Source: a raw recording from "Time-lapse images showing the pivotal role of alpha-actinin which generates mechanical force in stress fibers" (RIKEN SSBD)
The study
The authors deplete the actin crosslinker alpha-actinin in mouse C2C12 myoblasts with an shRNA against all four isoforms and compare them with cells expressing a non-targeting shRNA. The collection holds confocal time-lapse of stress fibers, FRAP of GFP-actin, and phase-contrast migration movies on glass or 2.3 kPa polyacrylamide gel.

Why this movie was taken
It is one of many single-cell migration recordings, made to compare knockdown with control and glass with soft gel. This one shows knockdown cells, seeded sparsely on fibronectin-coated glass and grown overnight. Grey is phase contrast (Nikon BioStation IM, 37 C, 5% CO2); there is no fluorescence, so stress fibers and alpha-actinin are not labelled. Single panel, 25 frames, 10 min apart, 0 to 240 min; 0.441 µm per pixel, field 353 x 265 µm. No stimulus or drug is recorded. One of 7 focal planes (2 µm apart) is shown throughout, with fixed contrast and no drift or background correction. Bright halos can clip. Stationary blurred rings or shading are probably out-of-focus material or optics, and a whole-field brightness change is probably instrumental (both inferred).

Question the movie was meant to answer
How do sparse alpha-actinin knockdown myoblasts on glass behave over 4 h, in position and shape?

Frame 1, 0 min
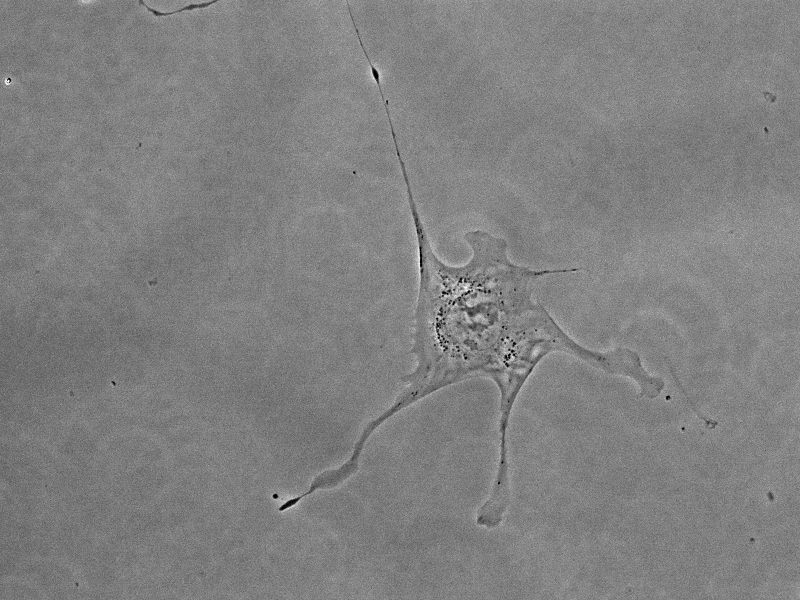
A single C2C12 myoblast sits on fibronectin-coated glass, gripping it through integrin adhesions. In a normal myoblast, Arp2/3-driven actin polymerization pushes out lamellipodia, adhesions anchor them, and myosin II contracts stress fibers to pull the body forward and release the rear. Alpha-actinin crosslinks actin filaments in those stress fibers and helps link them to adhesions. The recording asks how a cell depleted of it moves and reshapes on a stiff surface; neither actin nor the depletion itself is visible in phase contrast.

The cell now has no single front or rear. From a body roughly 50 µm wide it sends out several arms, one a thin process more than 100 µm long that leaves the field. The arms toward the lower side and the right end in or carry flattened lobes, probably local protrusions, and a broad ruffle-like lamella spreads from the upper margin. The inward-curving edges between arms suggest that the cortex is under tension between anchored sites, so some contractility probably remains. Short spikes along the left edge could be retraction fibers. Dark granules, perhaps lysosomes or lipid droplets, ring the large nucleus. Long tails may reflect poor rear release, but one frame cannot show which arms are growing or retracting.

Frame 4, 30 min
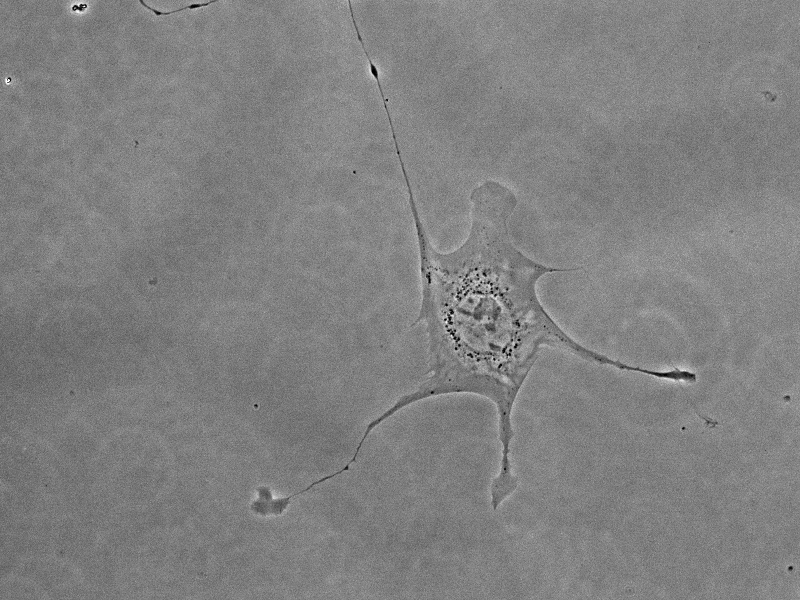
The cell is pushing out a new front while its other arms keep their hold, so it changes shape much more than position. The upper lamella advances steadily by about 20 µm, roughly 0.7 µm/min, as a thin, organelle-poor sheet. That fits branched actin polymerization at its edge and suggests protrusion does not require normal alpha-actinin levels. The nucleus shifts only a few micrometres, and the granules become a more even ring around it.

The arm tips work independently. The lower-left shaft thins to a thread while its tip spreads into a flat pad, so this arm is not simply a passive tail. The right arm loses its lobe and extends a narrow tip, while the lower arm's end condenses and then flattens again. The long upper process barely changes. Cytoplasm probably drains from the thinning shafts while adhesions hold their ends. The smooth concave margin at the right suggests sustained cortical tension, but without a control these behaviours cannot be assigned to the knockdown.

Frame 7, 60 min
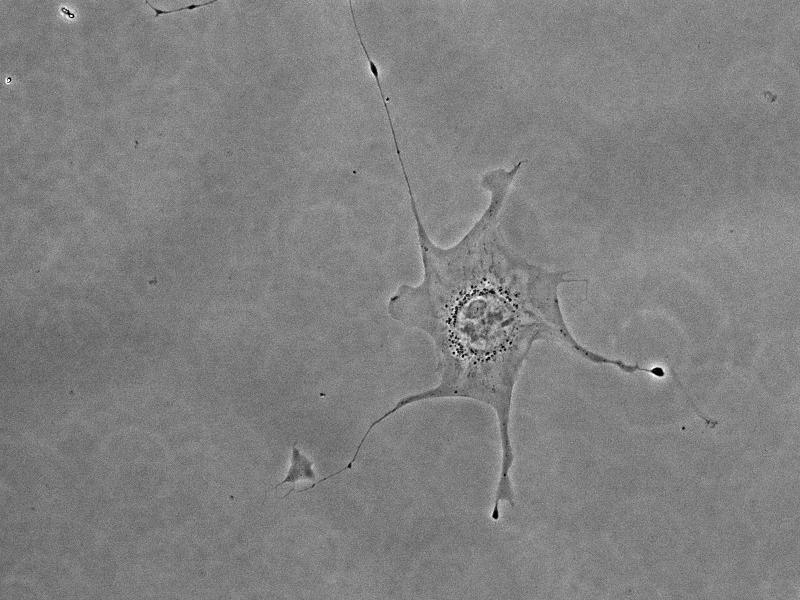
The cell keeps exchanging one local front for another, so its protrusions fail to add up to travel, and the nucleus stays within a few micrometres of where it was. The upper lamella, which I called a new front, did not stay one: it narrows into a leaning arm with a ruffling tip. Meanwhile the left margin pushes out a small stalk at 50 min that widens into a rounded lamella by 60 min, and the body spreads about 10 µm on its right side.

Two older arms lose grip. The right tip rounds into a bulb and withdraws roughly 15 µm, while the lower tip advances until 50 min and then collapses. Their compact shape suggests adhesion release with elastic or myosin-driven recoil.

The lower-left pad moves about 20 µm back toward the body while the bend in its tether stays put and fine fibres loop near it. It was therefore probably crawling as a nearly independent fragment rather than being reeled in. Whether it has separated is unclear.

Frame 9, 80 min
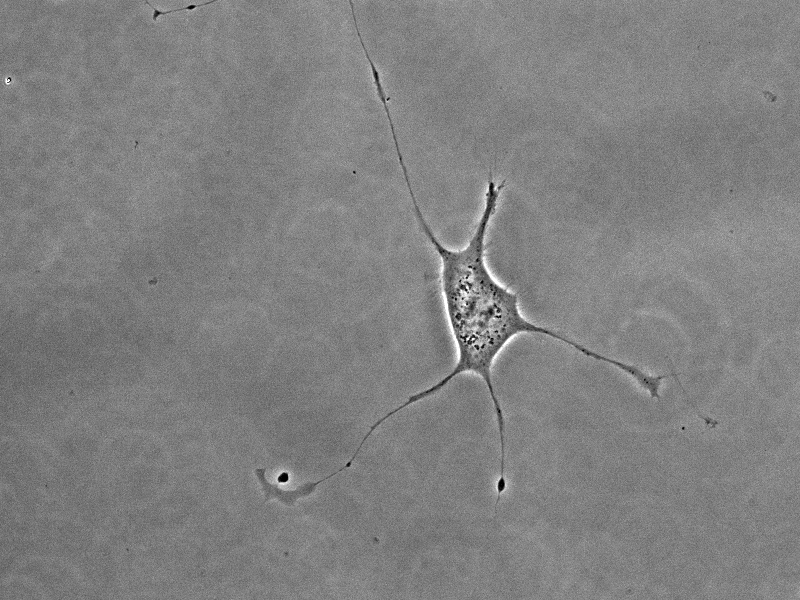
The cell is probably entering mitosis, pulling in its spread body while most arms stay attached. Its nucleus already looked different at 70 min: the dark nucleoli had faded into a finely mottled texture inside a rounded outline, as expected when chromosomes condense and nucleoli dissolve in prophase. By 80 min the nuclear outline is lost, the granule ring breaks up and irregular dark clumps lie between the granules, which fits nuclear envelope breakdown, although no individual chromosome can be identified. Between 70 and 80 min, body width falls from over 50 to about 30 µm; fine retraction fibres at the flanks mark former adhesions, and the stronger phase halo fits a thicker body. Cells entering mitosis typically dismantle focal adhesions while RhoA-driven cortical tension rises [PMC7423972]. A purely contractile pull-in is the alternative, but it would not explain the nuclear change.

The arms again behave separately. The upper tip spreads a lobe at 70 min, then collapses; the right bulb respreads into a fan, showing that its withdrawal was reversible; and the lower tip beads and recoils further. At lower left, the old pad seems to condense into a dense body while a new flat sheet spreads beside it. This supports a semi-independent fragment, though separation remains unproven.

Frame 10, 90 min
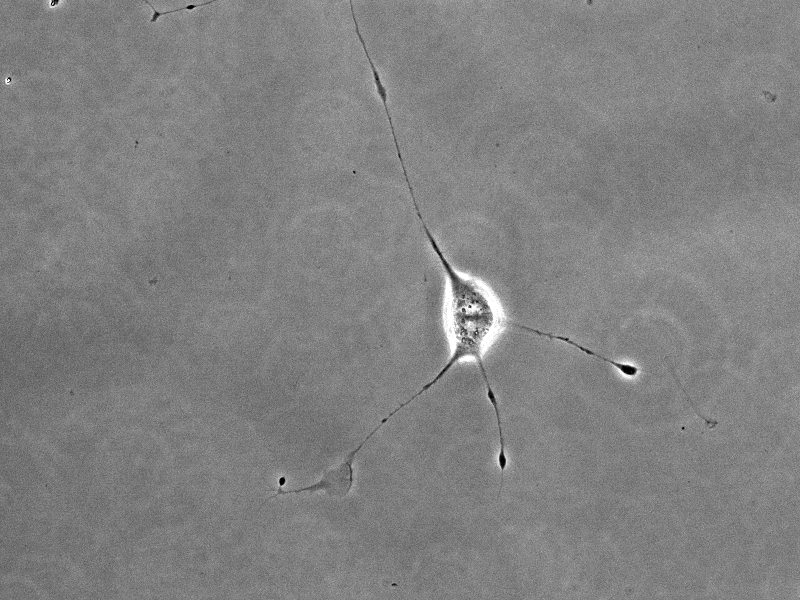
The cell is in mitosis, apparently at metaphase: a dark bar about 13 µm long now crosses the body between two clearer zones, as expected for chromosomes aligned on a plate with spindle on either side.

The body shrinks further to about 36 by 20-25 µm, with a strong halo from its greater thickness. In other cells, rounding combines adhesion disassembly, RhoA-driven cortical myosin and osmotic pressure, and losing crosslinkers such as alpha-actinin lowers mitotic cortical tension [PMC7423972]; here rounding proceeds despite the intended depletion, but remains incomplete. The upper arm is absorbed, while the right and lower tips round up and recoil roughly 10-15 µm along beaded shafts. The long upper process and the lower-left tether hold, and the plate lies across their axis, so retained anchors may be orienting the spindle.

The lower-left sheet nonetheless moves about 20 µm bodyward, leaving the dense body behind: it still behaves semi-independently.

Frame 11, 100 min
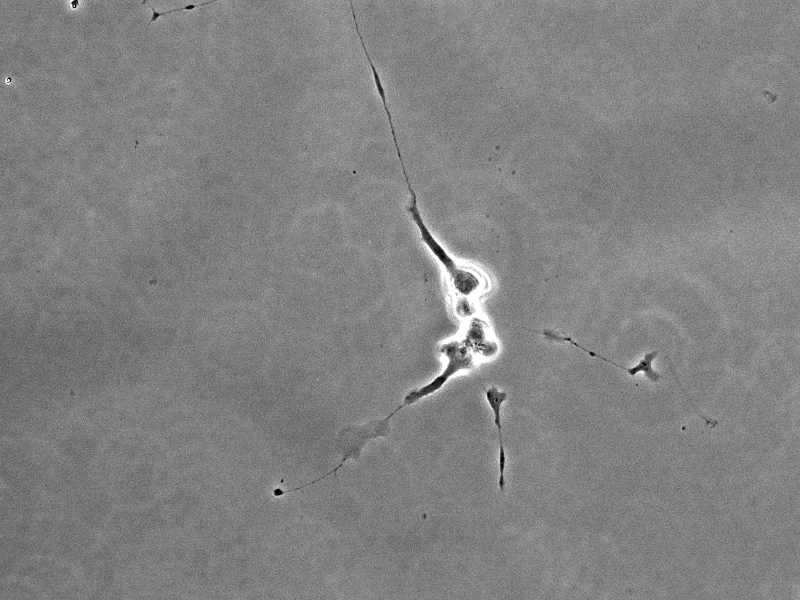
The cell has gone from metaphase into cytokinesis within 10 min. The plate is gone, and a deep constriction sits at about its former level, probably the actomyosin furrow between two daughters strung along the axis of the two retained anchors. That supports the spindle alignment I suggested. Separated chromosomes and complete abscission cannot be made out.

The lobes on both sides, including a small one above the furrow, look like blebs, where cortical pressure pushes out weakly supported membrane. In NRK cells, alpha-actinin depletion has been reported to speed furrowing and cause ectopic furrows; lobes are not furrows, however, frames 10 min apart cannot time furrowing, and normal dividing cells bleb too. Cytoplasm seems to be driven outward, as both anchored processes thicken for some 25-30 µm, giving each daughter a ready-made arm.

The lower arm shows no visible link to the body across about 15 µm and spreads a fan at its inner end. The right arm keeps at most a faint thread and flattens at both ends. These ends apparently keep assembling protrusive actin far from any nucleus. The lower-left sheet still advances along its tether toward the body.

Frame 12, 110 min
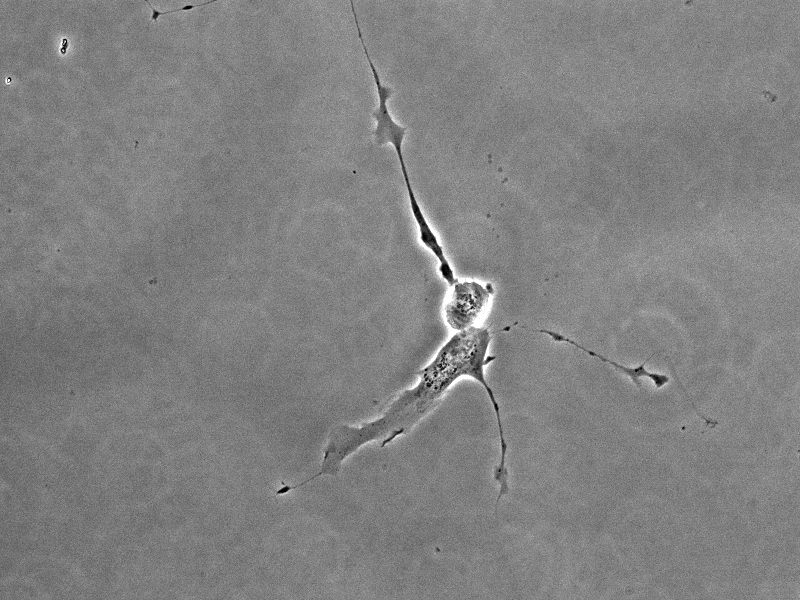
The two daughters are leaving mitosis at different speeds. The lower one has already respread to roughly 90 µm, while the upper stays a compact, haloed ball about 20 µm across. The blebs are nearly gone, so cortical pressure has probably fallen as mitotic contractility switches off and integrin adhesions rebuild. A tight constriction separates the daughters, but neither a midbody nor abscission can be resolved.

The lower daughter probably gains its head start from arms kept through division. Its broad lamella runs down the old tether and now includes the lower-left sheet, and its body tapers smoothly into the lower arm. Both pieces I treated as semi-independent or unlinked were therefore probably still joined by thin threads, although refusion is possible. A beaded filament also reaches from this daughter's flank to within about 5 µm of the right arm's inner thread, so that arm too may still be tethered.

The upper process spreads a flat lobe far from its rounded daughter, so protrusion there runs ahead of body spreading. Without control divisions, this asymmetry cannot be tied to alpha-actinin loss.

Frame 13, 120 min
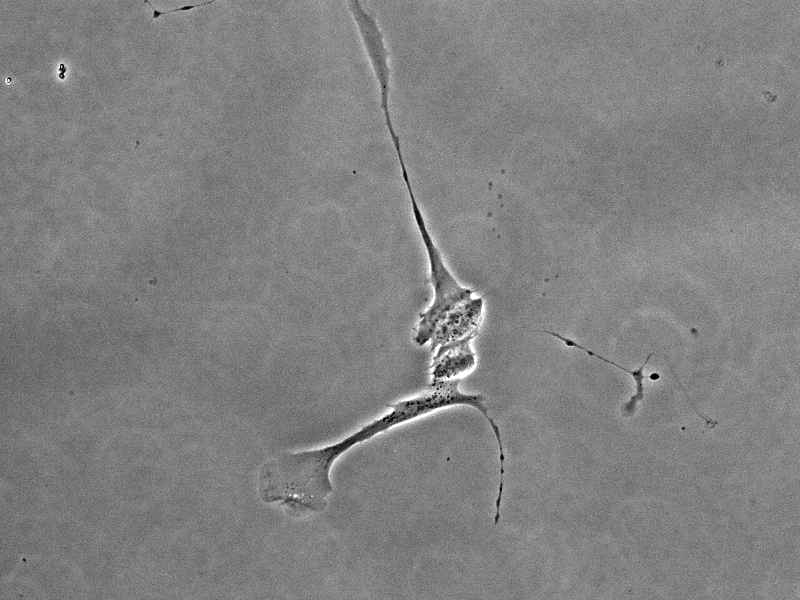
The two daughters swap states. The upper one now respreads, from about 20 to 30 µm across, loses most of its halo and fills the base of its retained process, as expected when mitotic cortical tension relaxes and adhesions rebuild. That process's flat lobe runs some 40 µm farther outward, so its protrusion is mobile rather than fixed to one anchor.

The lower daughter has not simply kept spreading. Most of its body pulls into a compact, granular segment about 20 µm wide, with short fibres along its flank, while its arm narrows into a taut shaft and ends in a ruffling fan about 30 µm wide. The fan advances at roughly 3 µm/min and probably swallows the dense body. Granules entering the shaft suggest cytoplasm is moving toward this new front. Constrictions bound the compact segment on both sides; the upper is probably the division boundary, but abscission remains unresolved.

The lower arm collapses to a beaded thread. The right arm, with no visible link to the cell, still reshapes its tip.

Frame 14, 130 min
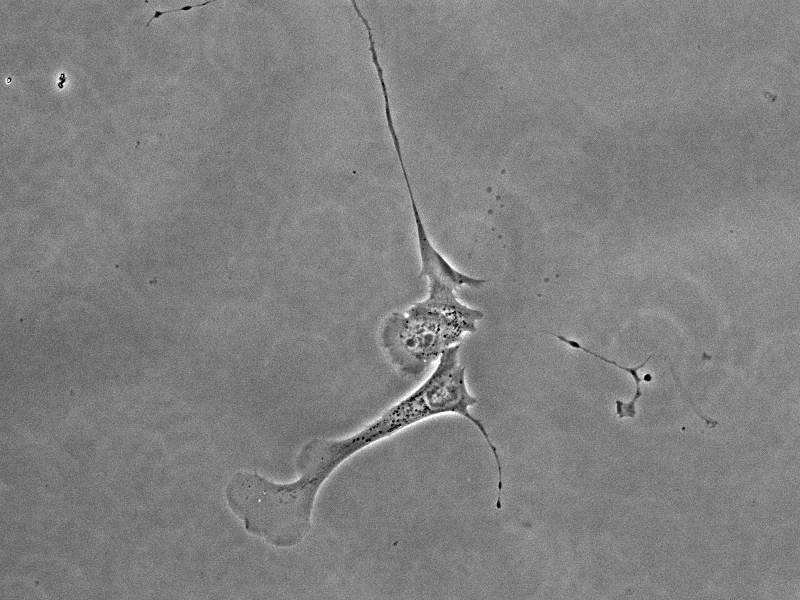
Both daughters are back in interphase shape, and the lower one is becoming polarized. Its compact segment flattens and shows an outlined nucleus about 15 µm long, with granules packed into the arm ahead of it, consistent with a re-formed nuclear envelope. The lower constriction has vanished, supporting the upper one as the division boundary. The nucleus lies roughly 10-15 µm farther from the sister, while the fan advances about 15 µm and a second lobe buds from the widened shaft. Protrusion and probably forward cytoplasmic flow are now aligned, but whether this becomes sustained travel is unknown.

The upper daughter spreads a crescent lamella about 10 µm deep on one side. Its opposite margin becomes concave between pointed tips, as if tension acts between surviving adhesions. The flat lobe that was moving outward along its long process is no longer in view; it may have collapsed or travelled out of the field. Dark bodies in its centre could be nucleoli, but the nuclear boundary is unclear. The daughters still touch, without resolvable abscission. The lower arm recoils several micrometres, while the right arm keeps remodelling.

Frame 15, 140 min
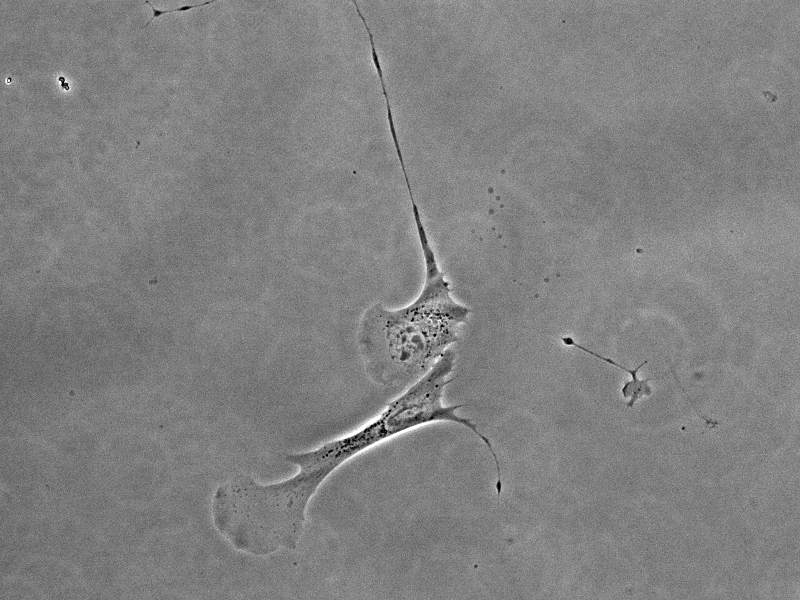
The lower daughter is now translocating: its nucleus moves about 15-17 µm along the shaft toward the fan while stretching to roughly 20 by 9 µm. The nucleus probably follows through myosin contraction or microtubule motors, with the narrow shaft squeezing it. The fan slows to about 0.6 µm/min, so the nucleus is catching up with an established front. The second lobe sharpens into a pointed tip beside a concave edge, leaving one dominant front.

The upper daughter extends its lamella about 8 µm farther, and its nucleus shifts several micrometres the same way. Clustered dark bodies inside a rounder outline now look more like nucleoli. On the opposite margin, one long tip lets go and recoils about 17 µm, leaving small blebs, so this cell is polarizing too. The lower daughter's rear still presses against it, without resolvable abscission.

The lower arm recoils about 7 µm more. The isolated right arm rounds up its body-facing end while its far pad respreads.

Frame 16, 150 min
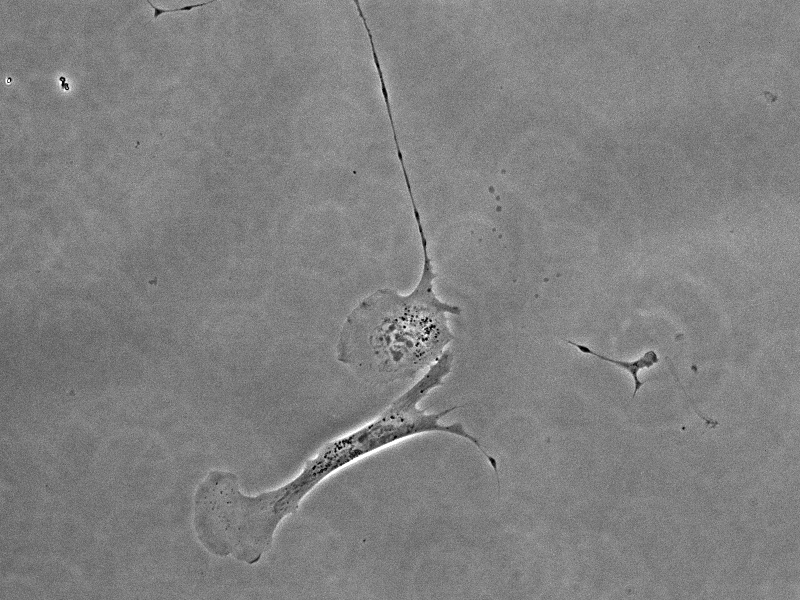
Each daughter now advances behind a single leading sheet, and the lower one's travel is what widens the distance between them. It keeps translocating: its fan advances about 9 µm and its nucleus another 12-15 µm, so the nucleus is keeping pace with or gaining on the front. The competing pointed tip recoils about 11 µm into the shaft, leaving one front, probably because membrane and actin supply favour the fan. The rear drains into a fork, one tail still against the sister and the other the old lower arm, whose bulb recoils about 11 µm.

The upper daughter extends its lamella about 9 µm and its nucleus shifts roughly 4 µm the same way, which is sideways to its sister rather than away from it, with granules gathering behind the nucleus. The blebs opposite are gone and the remaining tip thins to a stalk. Its long process empties into a beaded thread but stays anchored, as expected when cytoplasm withdraws from a membrane tube under tension.

The tail contact persists, so abscission remains unresolved. The isolated right arm draws its inner end about 8 µm outward and swaps its pad for a lobe on another side.

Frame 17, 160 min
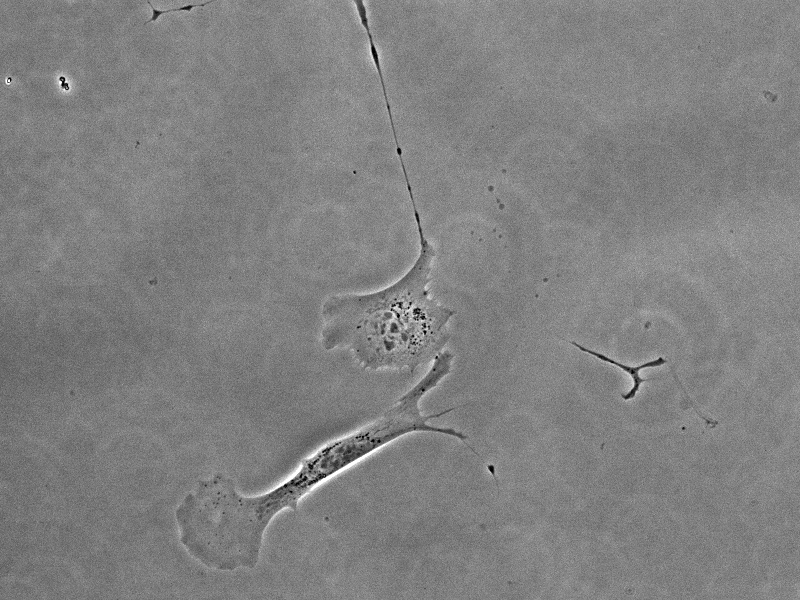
The lower daughter's body keeps closing on its own front. Its nucleus moves another 17-19 µm along the shaft while the fan advances about 8 µm, and granules that led it now flank and trail it, so the nucleus is moving past them rather than simply drifting with the cytoplasm. Actomyosin or microtubule motors could drive this. The rear releases piecemeal: the old arm withdraws about 13 µm from its bulb, which stays put on a fine thread, probably still adhered. The blunt tail slips only about 3 µm; a narrow gap from the sister seems to open, suggesting but not proving abscission.

The upper daughter is less committed than my "single leading sheet" implied. Its crescent narrows into two lobes, gaining about 7 µm, while the lower flank becomes scalloped and the cell spreads up its process base. A long concave edge suggests tension between these anchors. The nucleus shifts several micrometres.

The isolated right arm flattens its inner bulb and becomes Y-shaped, so it still remodels without a nucleus.

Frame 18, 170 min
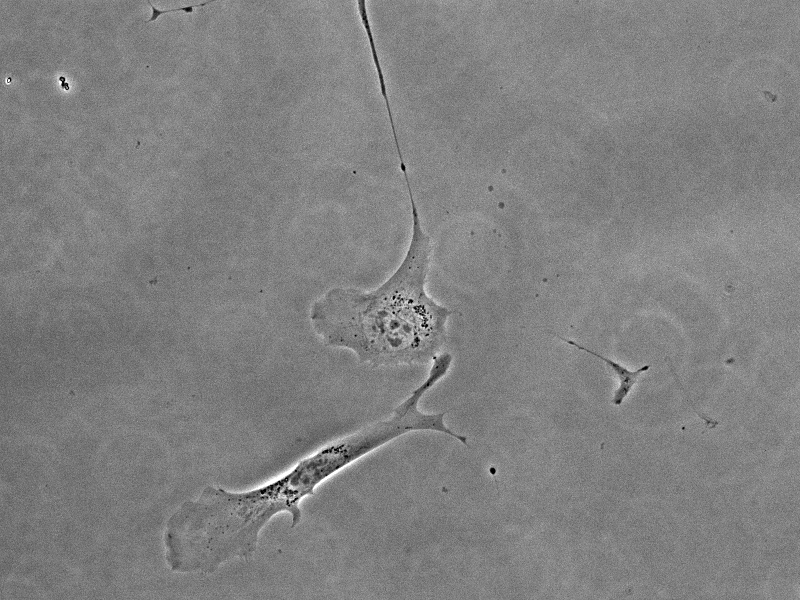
The lower daughter keeps travelling toward its fan, but more slowly, and its rear may now be limiting. Its nucleus advances about 13 µm and the fan edge only about 5 µm. The granules behind the nucleus move roughly as far as it does, while another cluster packs the neck ahead. Over this step they travel as a group, so my idea that the nucleus slips past the granules holds only for the previous interval. The blunt tail stays where it was and thins into a neck behind a bulbous end, as expected if that adhesion resists while the body pulls away. Membrane now webs the base of the other tail, whose tip also holds. On the shaft flank opposite the side tip that recoiled at 150 min, a tiny spike grows about 8 µm into a hook, so the single front is not fully secure.

The upper daughter merges its two lobes into one lamella, gaining about 5 µm, and fills the process base some 15 µm farther up. Its nucleus stays put, so opposing anchors are probably cancelling traction. The isolated right arm recoils about 8 µm from its outer thread.

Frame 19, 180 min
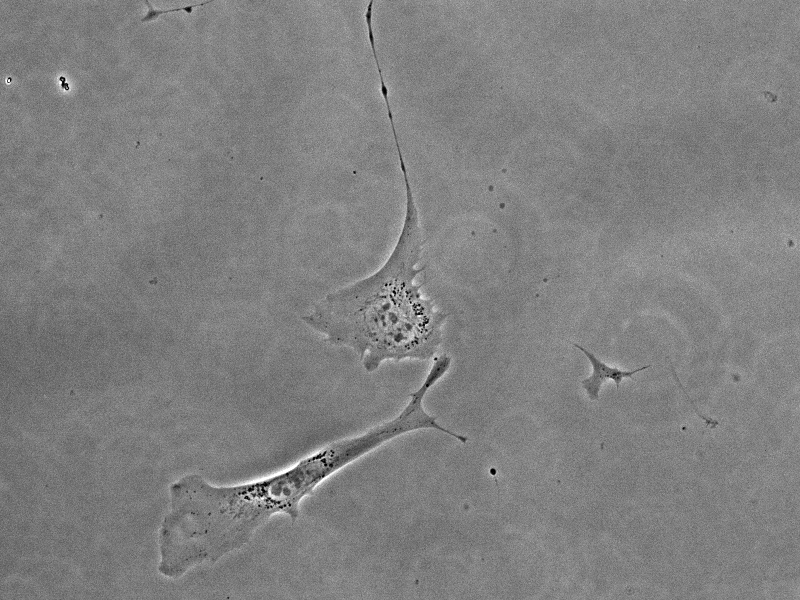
The lower daughter keeps moving, but less each step, and its front now broadens more than it advances. Its nucleus moves about 9 µm with the granules ahead of it, while trailing granules cover only 6-7 µm. The fan edge gains about 3 µm but respreads sideways from about 37 to 45 µm across. The hook's tip stays put as its base broadens, so it is not becoming a rival front. Both tail tips still hold while the web between them drains and the shaft thins, suggesting that rear adhesions are the brake.

The upper daughter loses its rounded lamella, which collapses to pointed tips with straighter edges between them; a small blunt lobe appears on the sister-facing side. Its opposite flank pulls in between several spikes, probably adhesion sites resisting cortical tension. The cell fills its process another 15 µm or so, and the nucleus shifts about 3 µm that way, so its axis may be turning.

The isolated arm shortens and thickens its inner thread, shifts about 9 µm inward and respreads a pad.

